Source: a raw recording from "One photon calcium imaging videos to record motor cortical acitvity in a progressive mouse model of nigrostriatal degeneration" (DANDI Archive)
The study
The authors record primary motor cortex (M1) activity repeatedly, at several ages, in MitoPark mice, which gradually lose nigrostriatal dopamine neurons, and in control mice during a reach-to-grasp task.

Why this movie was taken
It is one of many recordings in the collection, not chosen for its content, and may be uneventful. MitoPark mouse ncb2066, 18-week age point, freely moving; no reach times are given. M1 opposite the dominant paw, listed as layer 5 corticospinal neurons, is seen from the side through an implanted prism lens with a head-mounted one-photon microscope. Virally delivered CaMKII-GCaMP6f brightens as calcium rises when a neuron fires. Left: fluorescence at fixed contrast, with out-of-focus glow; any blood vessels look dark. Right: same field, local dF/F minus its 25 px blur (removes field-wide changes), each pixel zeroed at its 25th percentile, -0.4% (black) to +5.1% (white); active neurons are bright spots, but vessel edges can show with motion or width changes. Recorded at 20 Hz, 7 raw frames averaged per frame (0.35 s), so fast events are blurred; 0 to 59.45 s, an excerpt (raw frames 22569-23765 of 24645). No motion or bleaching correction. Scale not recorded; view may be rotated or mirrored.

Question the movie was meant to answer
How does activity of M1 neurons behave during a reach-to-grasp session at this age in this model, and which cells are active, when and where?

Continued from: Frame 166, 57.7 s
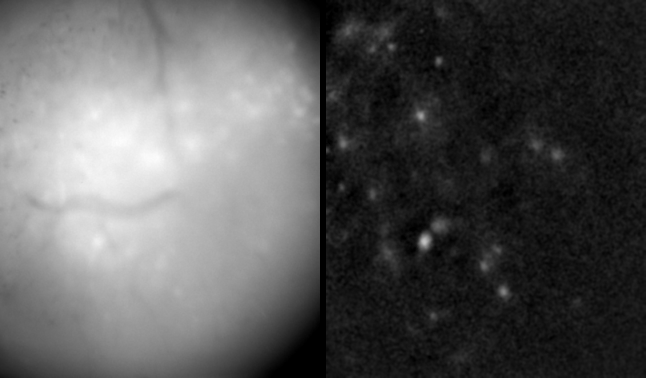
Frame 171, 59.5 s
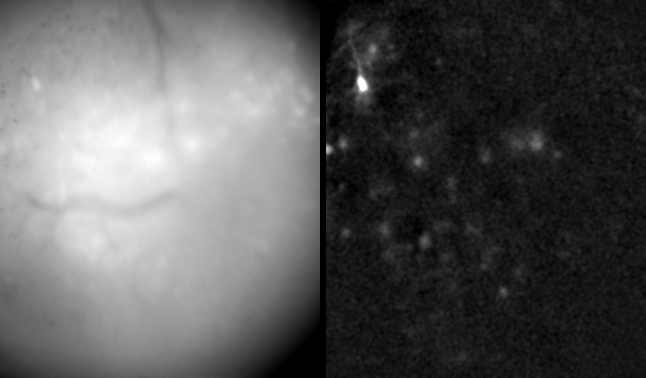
M1 lets the newly recruited ensemble fade and shifts its strongest firing to one pyramidal neuron near the upper margin, on the side opposite the steadily bright cells. The neuron emerges at 58.4 s, changes little by 58.8 s, then about doubles at 59.1 s and is still climbing at 59.5 s, also in raw fluorescence, so an early burst is probably followed by faster spiking. It ends about twice as bright as the pyramidal cell was at its peak near 0.3 s. Its apical process becomes clear as the soma jumps and forks toward the upper margin, with a faint basal flare. Back-propagating spikes could raise dendritic calcium this way, though weaker earlier signal may have gone undetected. Soma, process and fork match the neuron that led at 0 s, so it is probably the same cell.

The persistent neuron keeps dimming, and the pair beyond the upper vessel weakens before one member rebounds beside a diffuse patch at 59.5 s. A neuron near the horizontal vessel peaks at 58.4 s and fades, while another above that vessel strengthens last.

Displacement is slight during the pyramidal neuron's main rise, favouring firing. No reach can be identified.

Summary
Spiking lets calcium into M1 excitatory neurons, and GCaMP6f reports it in somata and sometimes dendrites. Over this minute, M1 activity stayed sparse and its active set kept changing. A pyramidal neuron led at 0 s and faded over about three seconds. Small groups then took turns, with wider ensembles near 9, 13 and 22.7 s. The largest gathered from 33.6 s, was broadest around 35.3 to 36.7 s and thinned gradually. Below the horizontal vessel, one neuron active from about 19 s gave way at 24.1 s to an overlapping neighbour, the persistent neuron. That cell dimmed by 29.4 s, dominated from 35.0 through 39.5 s, slackened, strengthened again by 52.8 s and dimmed after 56 s, so it probably fired repeated long trains while many other cells fired shorter bursts. At 59.1 to 59.5 s a pyramidal neuron brightened strongly, with its forked apical process visible. Its soma and process match those at 0 s closely, so it is probably the same cell, re-recruited. Tissue displacement came and went, sometimes without recruitment.

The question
The movie answers this partly. It shows which cells were active, where and when: scattered, partly overlapping ensembles (22.7 and 36.0 s), repeated use of the row below the horizontal vessel (33.6 and 39.5 s), and return of the pyramidal neuron (0 and 59.5 s). Recruitment at 27.3 and 39.5 s in nearly still tissue, and low activity during displacement at 18.2 s, argue against motion alone producing the signals. Displacement and the number of active cells were only weakly related. It does not show how activity relates to reaching, because no reach times are given. A control clip and this mouse's 20-week clip also show sparse, shifting activity, but single clips with different fields or expression cannot show an effect of dopamine loss. Because dF/F is zeroed per pixel, steady firing may be missed.

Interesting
First, neighbours below the vessel were only partly coupled. The persistent neuron's partner and the third cell in the row rose and fell together more than chance, whereas the persistent neuron's declines matched neither (33.6 to 39.5 s). Shared input may recruit some neighbours while each cell's own excitability or inhibition sets how long it fires. Confidence is moderate, since overlapping glow can mimic co-activity. Motion-corrected source extraction with shuffled onset and offset correlations, over the whole session, would test it.

Second, the pyramidal neuron's apical process brightened as its soma jumped (59.1 s). This could reflect back-propagating spikes, although dendritic input could contribute; in visual cortex, trunk signals of layer 5 cells closely follow the soma's [PMC6974354]. I am fairly sure it is a dendrite, but frames 0.35 s apart cannot order the two. Fast two-photon imaging of soma and dendrite, with dendritic channel block, could separate these.

Third, the steadily bright cells opposite the pyramidal neuron showed few convincing transients. In still tissue most changed by about 0.5% or less, against 4 to 7% in the strongest cells elsewhere. They may overexpress GCaMP, have high resting calcium or fire tonically. Confidence in the difference is moderate, because displacement obscures them, and low in any cause. Histology of nuclear filling, calcium-independent imaging and comparison with control mice would help.

